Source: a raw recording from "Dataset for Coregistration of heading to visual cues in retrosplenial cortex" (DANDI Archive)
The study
The authors ask how mouse retrosplenial cortex aligns the sense of heading with visual landmarks. Awake, head-fixed mice stand in an air-floated circular chamber with visual cues on its wall. A motor turns the chamber and the mouse walks along with the floor, so its heading relative to the cues changes while its head stays still.

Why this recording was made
It is one of many, not chosen for its content, from a session in which wall cues were swapped between recordings (here stripes). Female mouse SKKS091 (TITL-GCaMP6s, Slc17a7-Cre) expresses the calcium indicator GCaMP6s, brighter when a neuron fires, in excitatory neurons; cell bodies and neuropil are imaged by two-photon microscopy at 920 nm. One greyscale panel, 1.82 µm per pixel, about 690 µm across. 180 frames, 0.3 s apart, 0 to 53.7 s (the file's rate field disagrees with this timing). Chamber still 0 to 3.8 s, then turning at about 20 degrees/s from 3.9 s to the end; back at the starting heading (33 degrees) at 21.9 and 39.8 s. Lights on or off is not recorded. Each frame averages three raw frames, 2x2 binned and lightly smoothed, with fixed contrast; motion and bleaching are uncorrected. It is an excerpt.
Question: which cells or regions change brightness, when, and is there any relation to chamber movement or heading?

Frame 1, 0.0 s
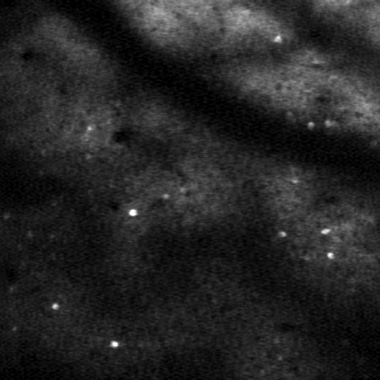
The excitatory neurons of mouse retrosplenial cortex combine visual landmark input with self-motion signals, and in other work some of them fire preferentially at particular headings. Here the fixed head removes most vestibular rotation cues, so when the chamber turns, any heading signal must come from the striped wall, if lit, and from the animal's stepping. When these neurons fire, calcium enters and GCaMP6s brightens, then fades over roughly a second or more, so the signal trails and smooths the spiking.

At 0.0 s the chamber is still at 33 degrees, making this a short baseline. About ten compact, roughly soma-sized spots, scattered on both sides of the broad dark band, stand out from a dim, finely textured neuropil of mingled dendrites and axons. They are probably cell bodies that are firing or have just fired, but one frame cannot exclude steady high expression or calcium-overloaded cells. Most other excitatory cells are hard to separate from neuropil, as expected if they are quiet. The broad dark bands are probably shadows of surface vessels, whose blood absorbs light, so the brighter neuropil beyond the main band need not be more active. Heading tuning cannot be judged yet; it would require a cell to brighten again at the same heading on later turns.

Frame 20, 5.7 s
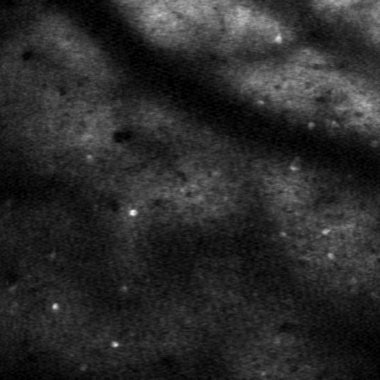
A small, mixed set of excitatory neurons changes activity around the start of rotation, and the whole network then brightens briefly. One cell just below the main vessel shadow is indistinct at 3.9 s, bright by 4.8 s and still lit at 5.7 s, suggesting a spike burst within about a second of chamber movement. A fainter cell on the opposite edge of the shadow emerges by 4.8 s and strengthens by 5.7 s. A cell about 25 µm from the first, visible during the still period, has faded by 3.9 s. Far below the centre, another climbs between 3.0 and 3.6 s, before the chamber moves, so not every change follows rotation.

At 5.7 s neuropil across the field is about 4 to 16% brighter than at 5.1 s, most in the lower tissue. The unevenness argues against a simple gain change; shared input, perhaps from arousal or stepping, is a plausible cause, though dark gaps also look sharper, so a small focal shift could contribute. Several of the brightest spots persist, some dimmer. Moving stripes, stepping, arousal and the new heading, about 36 degrees from the start, cannot be separated on one pass.

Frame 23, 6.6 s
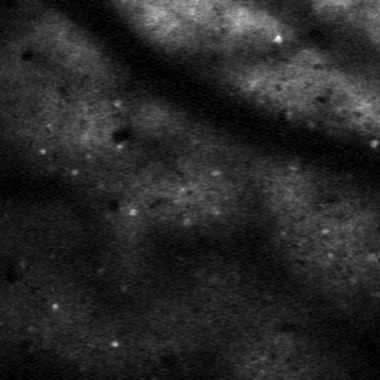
The active set of excitatory neurons turns over as the chamber rotates from about 36 to 54 degrees past its start. A cell at the far end of the main vessel shadow is faint at 5.7 s, bright by 6.0 s and still lit at 6.6 s, as expected from a spike burst whose calcium outlasts it. Several others emerge around the small dark vessel profile and in the central neuropil, staggered between 6.0 and 6.6 s. Meanwhile the two cells flanking the shadow that lit up after rotation began are fading, at a pace compatible with GCaMP6s decay once firing slows.

The new cells appear on the crest of a brief field-wide brightening: neuropil is at its highest at 5.7 to 6.0 s and eases by 6.6 s in every part of the field. A short bout of shared input, as arousal or the first steps could give, may therefore have recruited some of them. Different cells preferring successive headings or stripe views would also fit. Some dark profiles change sharpness, so slight focal drift may contribute, although the staggered onsets suit firing better than a single jump.

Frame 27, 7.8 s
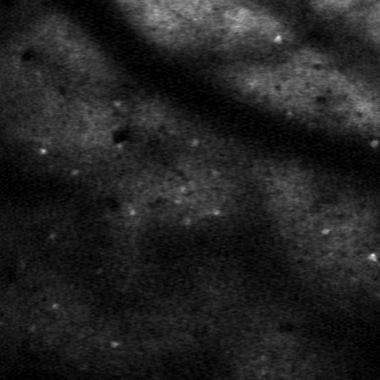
The neurons that were brightest before rotation lose calcium while others take over, as the chamber turns from about 54 to 78 degrees past its start. The bright cell at the lower left of the central tissue, three beyond the vessel shadow and two far below the centre have fallen to roughly 20 to 60% of their still-period signal. Their slow, separate declines suit firing that tapers off as the starting heading is left behind, but ageing of an initial burst would look the same.

The clearest recruit lies near the field edge, beyond and below the far end of the main vessel shadow. It is faint at 6.6 s, climbs through 6.9 and 7.2 s, and is among the brightest cells by 7.5 s, probably because several bursts add calcium faster than it is cleared. A central cell brightens by 6.9 s, and another emerges between the small vessel and the main shadow.

Neuropil dims by about 10% across the field, as the brief brightening near 6 s passes. A small focal shift may add to the losses, but would not readily explain separate, staggered rises. A first pass cannot exclude stepping, arousal or spontaneous bursts.

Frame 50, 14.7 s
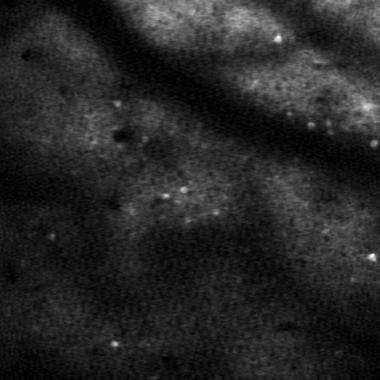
Different excitatory neurons become active as the chamber turns from about 78 to 216 degrees past its start. A cell left of the small vessel fades by 10.2 s, as expected once firing stops. On the upper flank of the main vessel shadow, a group of cells is faint at 11.4 to 12.3 s, clear by 13.5 s and still lit at 14.7 s. A central cell emerges by 12.3 s and, with its neighbour, is bright by 14.7 s.

The lower-left central cell and one of the cells beyond the shadow, both prominent before rotation, stay dim throughout this part of the turn, so fixed high expression does not explain their earlier brightness. The bright field-edge cell stays lit throughout, across about 138 degrees. That is far longer than one GCaMP6s decay, so it probably fires repeatedly; narrow heading tuning is unlikely. The bright cell above the shadow falls to under half its usual signal by 13.5 s and returns by 14.7 s.

Neuropil beside the flank group brightens and nearby dark profiles change, so local input or a focal shift could contribute. Heading preference still needs a second pass.

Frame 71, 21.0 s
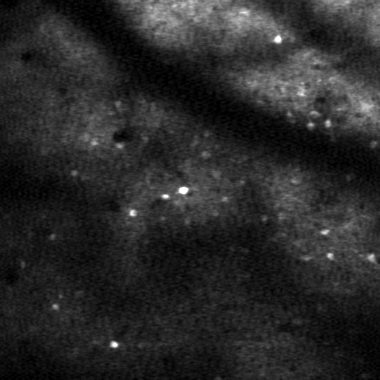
Neurons that were lit before rotation become active again as the chamber turns from about 216 to 342 degrees and nears its starting heading, the first hint of a heading preference. The lower-left central cell, bright until about 6 s, strengthens gradually from about 17 s and is strong by 18.9 s. Beyond the vessel shadow, two more of the original cells are clear by 19.8 s. The turn is not yet complete, so this is a broad return, and a slow change of arousal or focus could also produce it.

Elsewhere, one cell of the central pair climbs steeply between 14.7 and 15.6 s and stays saturated to 21.0 s, so it probably keeps firing across about 108 degrees. The field-edge cell dims after 18.0 s, favouring a long active period over fixed resting brightness.

Between 19.2 and 21.0 s neuropil brightens by about 14 to 20% across the field. A ring-like soma stands out on the upper flank, the pattern expected when GCaMP6s is excluded from the nucleus, and the cell above the shadow regains its signal. Shared input could explain this, but so could a focal shift.

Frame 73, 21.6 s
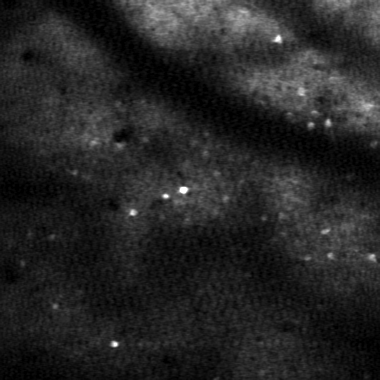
The central excitatory neurons hold their calcium signal while neuropil loses brightness across the field, so this interval probably shows a brief shift of the tissue, or a fall in shared input, more than a new hand-over of firing. Neuropil dims by about 4 to 11% within 0.6 s in every region, and the ring-like soma on the upper flank shrinks to a cap. Clearing GCaMP6s calcium should not reshape a soma, which favours a small focal change.

The loss is not uniform. Two cells just above the vessel shadow keep their contrast against the dimmer neuropil, while two of the start-lit cells beyond the shadow fall by about a third, so these may also be firing less. The brightest central cell is still saturated and its two neighbours stay lit, consistent with continued firing.

This makes the brightening at 21.0 s look more like a brief field-wide fluctuation than a burst confined to the flank. The chamber is now about 354 degrees past its start, so the test of repeated headings is only about to begin.

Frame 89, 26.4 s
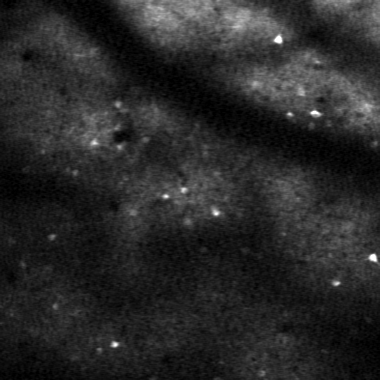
The second turn gives the first repeats that could reflect heading. The lower-left central cell and two start-lit cells beyond the vessel shadow hold until about 24.3 s and then fade. The central one crosses half its maximum about 60 degrees into this turn, against 48 degrees on the first. The field-edge cell is modest at 24.0 s and very bright by 24.9 s, about 42 to 60 degrees into this turn, close to its first-turn climb between 54 and 72 degrees. The central cell that rose near 60 degrees on turn one also climbs by 24.9 s. Broad heading or stripe preference is now more plausible, but two passes cannot exclude coincidence, posture or stepping locked to the chamber.

The upper flank shows the sharpest event: a soma in its middle doubles its signal between 21.6 and 21.9 s, at the starting heading, stays bright to about 24 s and then decays. A second flank cell brightens by 24.6 s and another more slowly, while two neighbours about 30 µm away fade. Such opposite changes favour firing over a focal shift. The saturated central cell declines over several seconds. If heading drives it, it should climb again near 33 s.

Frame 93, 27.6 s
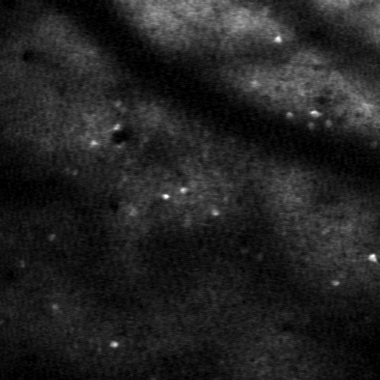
Activity is passing between nearby excitatory neurons as the chamber turns from about 90 to 114 degrees into its second turn. A cell against the upper edge of the small vessel is faint at 26.4 s, climbs through 26.7 and 27.0 s, peaks near 27.3 s and has eased slightly by 27.6 s. That is what a brief spike burst would produce. A thin streak beside it, clearest at 27.0 to 27.3 s, may be one of its dendrites filling with calcium. This cell showed no comparable burst on the first turn; the cell active near 42 to 54 degrees then lies on the opposite edge of the vessel.

The cell just above it fades, and the central cell farthest from the vessel dims steadily, as expected when firing slows. The central pair dips at 26.7 to 27.0 s and its lower-left member has recovered by 27.6 s. On the upper flank, two small cells become more distinct by 27.3 to 27.6 s.

Neuropil dims across the field by roughly 10 to 20%, so shared input may be falling or the focus shifting slightly, though neither explains the stepwise climb well. The field-edge cell stays very bright, again suggesting a broad active period.

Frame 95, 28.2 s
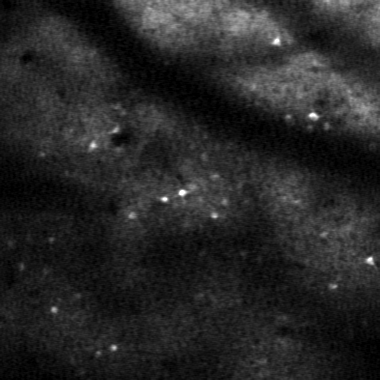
Another central excitatory neuron is probably firing a burst as the chamber turns from about 114 to 126 degrees into its second turn. It strengthens at 27.9 s and again at 28.2 s, while its bright neighbour about 35 µm away holds steady. A uniform gain change would not do that, and the two-step climb suits calcium building up over successive spikes. Meanwhile the cell against the small vessel is still clear but dimmer than at 27.3 s, continuing the decay of its earlier burst.

Several fainter cells around the central group, and one beside a lit cell far below it, appear nearly together at 28.2 s. The whole tissue also moves by about 5 µm and neuropil texture changes, so many of these are probably somata brought into focus by brain movement, perhaps during stepping. The upper-flank cell's small gain is ambiguous for the same reason. The field-edge cell stays bright, so its active period remains broad. One more visit to this heading, near 46 s, would test the central cell's preference.

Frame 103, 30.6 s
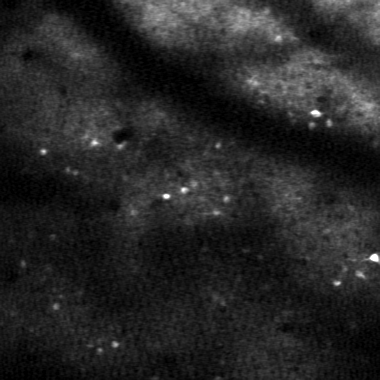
Firing passes to another scattered set of excitatory neurons as the chamber turns from about 126 to 174 degrees into its second turn. The tissue, displaced by about 5 µm at 28.2 s, is back near its place by about 29.4 s. Several cells that appeared with that jolt have strengthened by 29 s and remain lit afterwards, so movement alone does not explain them and they were probably firing.

A cell left of the small vessel, faint at 28.2 s, climbs by 29.1 s and stays lit, so it probably fires repeatedly. It rose near 48 degrees on the first turn, against about 130 to 145 now, which argues against stable heading tuning. Two dim cells below it appear by 29.7 s, and another near the main shadow at 30.6 s. In the central pair, one cell dims after about 28.5 s while its neighbour gains, which a uniform focal change would not produce. The cell above the shadow fades over about a second, at a pace that fits calcium clearance.

The field-edge cell is brighter at 29.1 s than at 28.2 s, and a thin process, probably a dendrite, shows beside it by 30.6 s. A nearby cell that gave no clear signal on the first turn emerges from 29.4 s. Stepping or arousal remain possible drivers.

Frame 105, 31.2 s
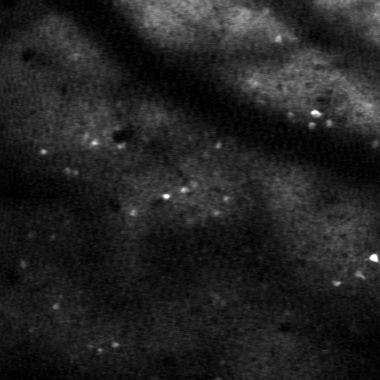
A few excitatory neurons gain calcium against a general dimming as the chamber turns from about 174 to 186 degrees into its second turn. A small cell beside the bright upper-flank group and one at the far end of the main vessel shadow emerge at 30.9 s and hold at 31.2 s, which could mark a few new spikes. The lower-left central cell makes a small rise from a low level, far below its brightness near the starting heading.

In the central pair, the lower-left member stays strong while its partner keeps declining, so the two neurons are no longer active together. The small flank cell's identity with the group that cleared near 192 degrees on turn one is uncertain, and its brighter neighbour was already active near 60 degrees this turn.

Neuropil dims by about 7 to 13% everywhere, several cells near the field edge weaken, and a thin dark line, probably a capillary, sharpens in the central tissue. A small focal shift or a fall in shared input therefore probably contributes to the losses, and perhaps to the faint appearances. The field-edge cell stays bright, though its dendrite-like process is less distinct.

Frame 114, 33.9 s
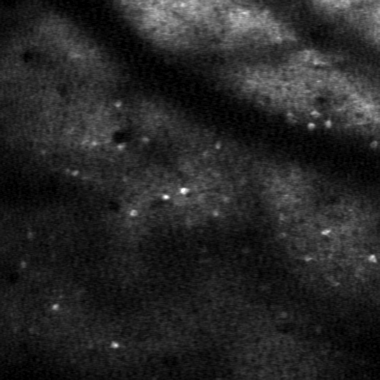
One central excitatory neuron probably fires a strong burst as the chamber turns from about 186 to 240 degrees into its second turn. The upper-right member of the central pair fades to a low signal by 33.0 s, is weak through 33.6 s and very bright at 33.9 s, while its neighbour about 35 µm away stays lit. The same soma climbed at 216 to 234 degrees on the first turn, so the rise I predicted near 33 s has come slightly late. This strengthens the case for heading or stripe preference, although it was also active between 100 and 170 degrees this turn.

Elsewhere, one of the start-lit cells beyond the shadow, about 100 µm from the field-edge cell, reappears at 33.0 s and strengthens through 33.9 s. The bright upper-flank cell fades over about two seconds while its two lower neighbours hold, favouring reduced firing. The field-edge cell dims after 32.4 s, roughly 70 degrees earlier than on the first turn, so any heading control is loose.

Between 33.3 and 33.9 s neuropil brightens by about 9 to 17% across the whole field, so shared input or a focal shift could add to these rises, but neither would make a single central soma double.

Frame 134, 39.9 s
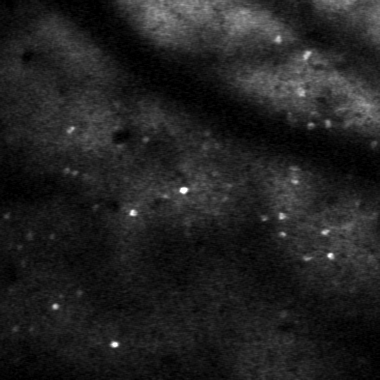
Neurons that were lit at the starting heading return as the second turn closes, and the central neuron fires in about the same part of the turn as before. Together these are the best evidence so far for heading or stripe preference. The central cell is saturated by 36.0 s and stays so to 39.9 s, about 280 to 360 degrees into this turn; on turn one the same cell held through this range. Its close partner fades. The third central cell, farther to the lower left, dims to 36.9 s and then recovers by 39.0 s, 20 to 40 degrees later than its first-turn rise.

Beyond the shadow, a start-lit cell about 75 µm from the field-edge cell climbs from faint at 37.8 s to bright at 39.0 s, near 340 degrees; it had risen near 320 degrees on turn one. The field-edge cell loses its signal by 39.9 s, ruling out fixed resting brightness. Other recruits are staggered, including a flank cell that flares at 37.2 s, without matching neuropil brightening, so firing explains them better than one focal jump. Slow focal drift, posture or stepping locked to rotation remain possible.

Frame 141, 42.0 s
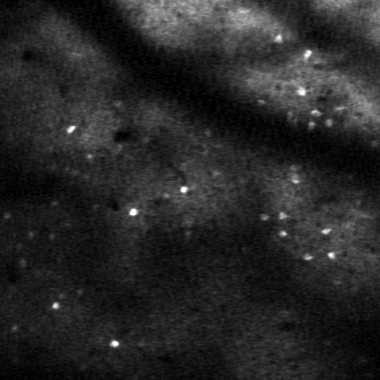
Several upper-flank excitatory neurons become more active as the third turn begins, from about 0 to 42 degrees past the starting heading. One soma in the middle of the flank is modest through 40.8 s, bright by 41.4 s and remains lit at 42.0 s, as expected from a spike burst outlasted by its calcium. The same soma flared at the very start of turn two, so the timing is similar but some 25 degrees later. A cell about 70 µm above it also strengthens, and a third flank cell, which brightened near 50 degrees last turn, begins to rise at 42.0 s.

Left of the small vessel, a cell strengthens from 40.5 s. It gave no clear signal at this heading on either earlier turn, so heading alone does not explain it. The brightest central cell eases slightly, as it did early in turn two. The start-lit cells near and below the shadow stay bright.

Neuropil rises by roughly 10 to 20% across the field by 42.0 s and dark gaps sharpen, so shared input or focus may add to the gains, but not to the central cell's opposite change. The field-edge cell has not visibly returned; its earlier timing predicts a climb near 43 s.

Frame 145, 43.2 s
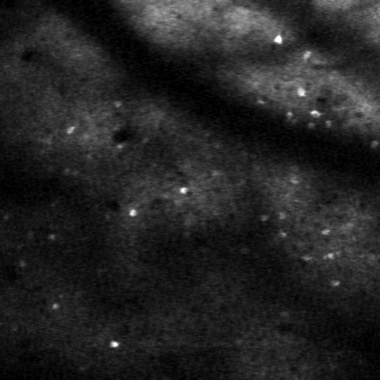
Excitatory neurons are handing over activity again as the chamber turns from about 42 to 66 degrees into its third turn, and a few repeat their earlier timing. A neuron on the upper side of the main vessel shadow, already lit at 42.0 s, climbs to near saturation by 42.6 s and holds, as expected from a fresh burst. About 60 µm away, the flank cell that had been strengthening dims, so a uniform gain change cannot explain both.

The cell at the shadow's far end emerges by 42.6 to 42.9 s, and one at the lower edge of the small vessel from 42.3 s. Both rose at about 42 degrees on turn one, so heading or stripe preference is possible. A flank cell peaks at 42.6 s, close to its climb near 50 degrees last turn, but it was silent there on turn one. The cell emerging near the field edge at 42.3 s is a neighbour about 80 µm from the field-edge cell, which stays dark; the predicted return has failed.

The cell left of the small vessel and the start-lit group beyond the shadow dim over about a second, which fits calcium clearance. Neuropil also falls by several percent, so focus may contribute.

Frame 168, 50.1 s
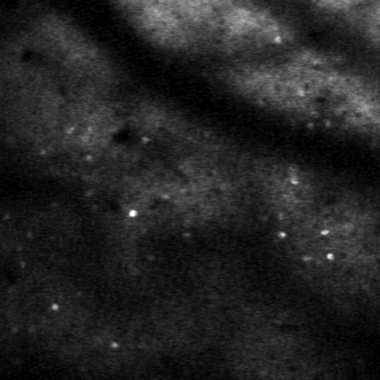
The start-lit neurons stay active as the chamber turns from about 66 to 204 degrees into its third turn, which breaks the heading pattern of the first two turns. The lower-left central cell is saturated from 46.8 s and stays so, although it was dim over much of this range before. Beyond the vessel shadow, one start-lit cell climbs by 46.8 s and two more by 47.7 to 48.9 s, at headings where they had been weak. The field-edge cell, bright over this range on both earlier turns, remains dark. If heading drove these cells, their preference has shifted or been overridden, perhaps by stepping, arousal or a slow focal drift.

The brightest central cell declines from about 43 s, rebounds at 45.6 s and is lost by 50.1 s, as expected once firing stops and calcium clears. The rebound, near 116 degrees, falls close to its second climb of the previous turn.

On the upper flank, one cell flares at 45.3 s and has faded to about half by 46.5 s, suggesting a brief burst. Neuropil brightens slightly across the field at the same time. Other flank cells dim in sequence. Several faint somata vanish near 46.8 s, perhaps partly through focal shift.

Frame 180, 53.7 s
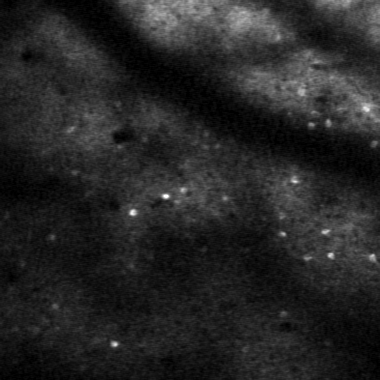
Excitatory neurons pass activity on again as the chamber turns from about 204 to 276 degrees into its third turn. The lower-left member of the central pair, faint at 50.1 s, climbs through 51.9 s and is very bright from 52.5 s, probably firing repeatedly. Its upper-right partner, which rose near 216 to 240 degrees on earlier turns, gains only modestly now, from about 52.2 s, near 250 degrees. Its third match is therefore late and weak.

Beyond the shadow at the field margin, the field-edge cell returns between 51.6 and 52.5 s, near 255 degrees, some 200 degrees later in the turn than before, which argues against a stable heading preference. On the upper flank, one soma flares at 51.0 to 51.3 s and fades unevenly; a cell nearer the field edge rises from 50.4 s and stays lit.

Far below the centre, one cell dims while another gains, favouring firing over a gain change. The third central cell, farther to the lower left, dims and then recovers at 53.7 s, possibly through focus. Stripes, tracked heading or rotation-locked stepping could all recruit such cells, but a sparse subset shows only loosely repeating activity.

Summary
Excitatory neurons of retrosplenial cortex combine visual landmark and self-motion signals. GCaMP6s reports their firing with a decay of roughly a second or more. Throughout the movie a sparse, changing set of neurons was active, roughly 4 to 17 strongly lit at once among about 100 detectable spots. Neuropil across the field brightened briefly at 5.7 s, within two seconds of rotation onset, and fluctuated by 10 to 20% later. The cells lit before rotation (one central, three beyond the vessel shadow, two far below) faded between about 5 and 9 s. Some returned near the starting heading at 17 to 24 s, faded again, and the group was bright from about 38 s. The field-edge cell did nearly the opposite: lit from about 7 s and again from 24.5 s, dark from 39.9 s until 52.5 s. The tissue jolted by about 5 µm at 28.2 s and recovered within 1.2 s.

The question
Individual neurons, more than whole regions, change brightness, at the times above. A relation to heading is suggestive over two turns and not sustained in the third. The lower-left central cell fell through half its maximum near 48 and 60 degrees and rose near 299 and 325 degrees; the field-edge cell climbed near 54 to 72 and 42 to 60 degrees. In turn three the start-lit cells stayed on past 200 degrees, and the field-edge cell stayed off until about 255 degrees. Across all cells, activity at matching headings correlated weakly between turns one and two (0.16) and hardly at all with turn three (0.04 to 0.06); five other recordings gave about zero (-0.05 to 0.04) between their first two turns. Start-lit cells were active with the chamber still, so rotation is not needed to activate them. Because the head is fixed, the vestibular input that dominates angular-velocity signals in mouse retrosplenial cortex (PMC8823706) is largely missing. Unrecorded stepping and lighting, focus, and fewer than three turns leave heading tuning, stripe responses and coincidence unseparated.

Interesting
1. The start-lit cells rise and fall together, and the field-edge cell moves opposite to them. They may share input. However, the fine texture of cell-free tissue, including dark gaps, changes along with them. Axial shifts of several microns occur in awake mice, although somata change relatively little with them (PMC7318612), and most of the texture (about 84 to 98% similarity between epochs) is preserved. Firing is likely to contribute, with moderate confidence; focus remains a rival. A static red marker and axial reference stack would test this.

2. The central pair, about 35 µm apart, is lit together at 14.7 and 28.2 s, but its upper-right cell dominates at 39.9 s and its lower-left cell at 53.7 s. The upper-right cell's main climb came near 216 degrees, then 240, then weakly near 250. A drifting preference or an unrelated slow rhythm could do this. The switch is clear; its cause is a guess. Tracking both cells with locomotion and pupil size recorded would help.

3. The neuropil brightening after rotation onset is among the largest of its kind in this movie. Two of five other recordings show a similarly exceptional rise within about a second of onset, and at least one shows none. Arousal or the first steps are likely drivers, with low to moderate confidence; repeated starts, lit and dark, would test this.

